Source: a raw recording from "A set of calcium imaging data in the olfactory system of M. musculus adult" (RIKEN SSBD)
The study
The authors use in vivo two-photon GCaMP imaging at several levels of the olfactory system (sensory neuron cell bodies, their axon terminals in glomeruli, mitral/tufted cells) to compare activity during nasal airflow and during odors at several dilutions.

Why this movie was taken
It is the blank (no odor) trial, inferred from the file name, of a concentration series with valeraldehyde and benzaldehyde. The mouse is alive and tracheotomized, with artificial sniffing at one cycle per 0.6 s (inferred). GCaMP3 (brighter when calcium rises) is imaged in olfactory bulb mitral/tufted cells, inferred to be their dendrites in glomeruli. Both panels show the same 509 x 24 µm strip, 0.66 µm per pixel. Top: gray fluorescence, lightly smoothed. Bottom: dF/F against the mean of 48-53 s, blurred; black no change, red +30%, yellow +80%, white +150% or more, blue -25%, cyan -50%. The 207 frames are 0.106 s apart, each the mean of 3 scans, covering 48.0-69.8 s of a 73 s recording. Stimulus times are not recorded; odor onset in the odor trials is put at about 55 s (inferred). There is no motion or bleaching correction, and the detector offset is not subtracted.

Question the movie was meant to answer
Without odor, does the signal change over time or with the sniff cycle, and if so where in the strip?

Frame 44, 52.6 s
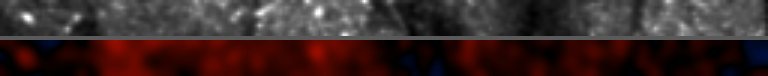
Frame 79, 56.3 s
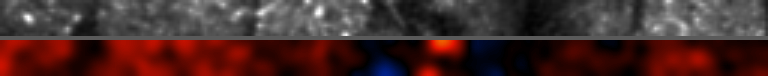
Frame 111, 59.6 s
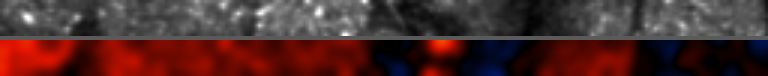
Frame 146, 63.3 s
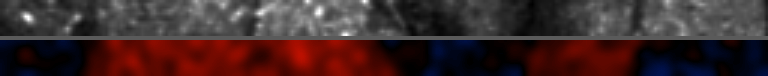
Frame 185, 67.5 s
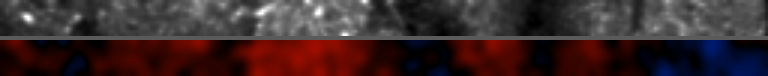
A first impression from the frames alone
The block changes in the opposite sense at both edges of the episode. Frames and notes: at 55.4 s the block is lowered while the dim-tissue spots and left end begin to rise. It misses a sniff peak and reaches about 18% below its mean at 55.8 s. At the other edge, as the left end falls to or below its mean (61.7-62.9 s), the block stands out as the most raised neuropil, averaging about 11% up, and by 63.6 s it is low again. In between it cycles with nearly its usual swing. Inference: the block marks stimulus on and off rather than presence, as would follow from transient lateral inhibition and rebound, or from brief airflow disturbances of opposite sign when valves switch.

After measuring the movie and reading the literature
A glomerulus dips at onset, rises at offset
In one mouse smell-center recording labeled "no odor", a brightly labeled patch lost one sniff response when an unmarked stimulus seemed to begin and gave two enlarged responses just after it seemed to end, which looks like inhibition and rebound but was not tested for cause.

The cause is untested: there is no nasal pressure, odor-sensor or valve record, no receptor block and only one blank trial. What is seen is this.

The strip crosses several glomerulus-like regions that follow the artificial sniff. Although the trial is labeled blank, several regions respond between about 55.3 and 61.3 s, the window of the odor responses in the other trials. Something was therefore delivered or switched.

In the bright block, one sniff response is lost at the start: cycle mean -7%, peak about zero, outside all 55 pre-onset cycles pooled from five trials (-5 to +4%; peaks 4 to 14%). The left end, dim spot and left neighbor do respond on that sniff, so the sniff was not absent everywhere; the V region dips slightly with the block. At the end, two cycles average +9 and +12% while the left end is at baseline. The left neighbor and V also rise, at about a third of the size, and the block's own level drifts up by about 2.5% after the episode. Between the edges its swing is unchanged and 0 of 9 cycles are negative. Image motion and global gain change are excluded.

Among four odor trials, three lose the first peak of this block and two have a later rise. The rise in those two barely exceeds later cycles of the same trials. The two strong-response trials end below baseline. In both weak valeraldehyde trials the block is mostly lowered during the odor (7 of 8 and 9 of 9 cycles), which the blank does not show. The blank's offset rise is also the largest of the three, though other glomeruli are least driven there. The blank is therefore not a smaller copy of the valeraldehyde pattern.

Inhibition at onset with rebound remains my leading account, at about 50%. A flow or pressure change at valve switching is a serious rival at 30%: the regions that rise afterward are the sniff-driven ones. Against it, sniff phase does not change and the offset cycles are lifted at trough as well as peak, although phase does not test the strength of a single sniff.

The nearest paper opened, PMC3578271, already reports odor-inhibited juxtaglomerular neurons with rebound (4 of 7) and OFF cells; suppressed mitral/tufted glomeruli are in PMC11908152. The probable source paper could not be read. What is left as new is one episode in a nominal blank. Its practical value is a caution that this blank should not be taken as a stimulus-free baseline.

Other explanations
(1) Airflow or pressure change at valve switching: 30%. For: sniff-driven B, A and V all rise after offset, and both B and V dip at onset. The blank's offset rise exceeds that in the odor trials, which does not scale with drive to other glomeruli. Against: L, S and A respond on the sniff B misses; mean sniff phase is unchanged (0.259, 0.252, 0.262, 0.253 cycles), though this does not test one sniff's strength; troughs rise with the peaks at offset, with cycle swing 0.22 and 0.20 against a usual 0.17 (range 0.10 to 0.25), more a shifted level than a stronger sniff; no rise in 2 of 4 odor trials, where aftereffects could hide it. No pressure trace.
(2) Inhibition at the sensory neurons, with release: 10%. Not testable here.
(3) Chance or slow drift: 7%. Onset lies outside 55 of 55 null cycles; the offset rise partly sits on an upward drift.
(4) Motion, focus or gain: 2%.

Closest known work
Nearest: PMC3578271 (opened by passages): mouse juxtaglomerular neurons with OFF responses, and odor-inhibited neurons of which 4 of 7 showed rebound firing. Same: fall at onset, rise at offset. Differs: single interneurons, real odors. Left as new: only that such a pattern appears once in mitral/tufted glomerular signal of a trial labeled blank.
PMC11908152 (opened by passages): mitral/tufted glomeruli suppressed by odor, including suppressed-to-excited types with concentration; no offset rebound in the passages read.
PMC6397952 (opened by passages): mitral/tufted cells signaling concentration steps up or down; single units.
PMC3610170 (opened by passages): apparent responses in clean air and at offset from sniff bursts in awake mice; a rival, but sniffing here is artificial.
PMC8127944 (opened by passages): extends its response window because inhibition evokes rebound in tufted cells.
PMC7378796 (opened by passages): sniff-locking; cites Iwata 2017.

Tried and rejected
Motion or focus shift: registration with a positive control, none; a first attempt failed with a software error. Sniff clock reset: phase unchanged. Offset rise private to the block: rejected, A and V rise too. Blank as a weaker copy of the valeraldehyde pattern: rejected, 0 of 9 against 7 of 8 and 9 of 9 negative cycles, and a larger offset rise. Leftover valeraldehyde alone: unlikely, since V rises to 0.76-0.82 in its first cycle at 1:2700 and 1:8100 but stays at about +0.04 in the blank; trace benzaldehyde or another odor is not excluded. Display or averaging: each frame averages 3 scans and there are about 5.6 frames per sniff, so peak heights vary with sampling; the 55-cycle null includes this and the onset is outside it. Fixed baseline division cannot create time-locked changes of opposite sign, and the 4 µm blur is much smaller than the roughly 65 µm block.

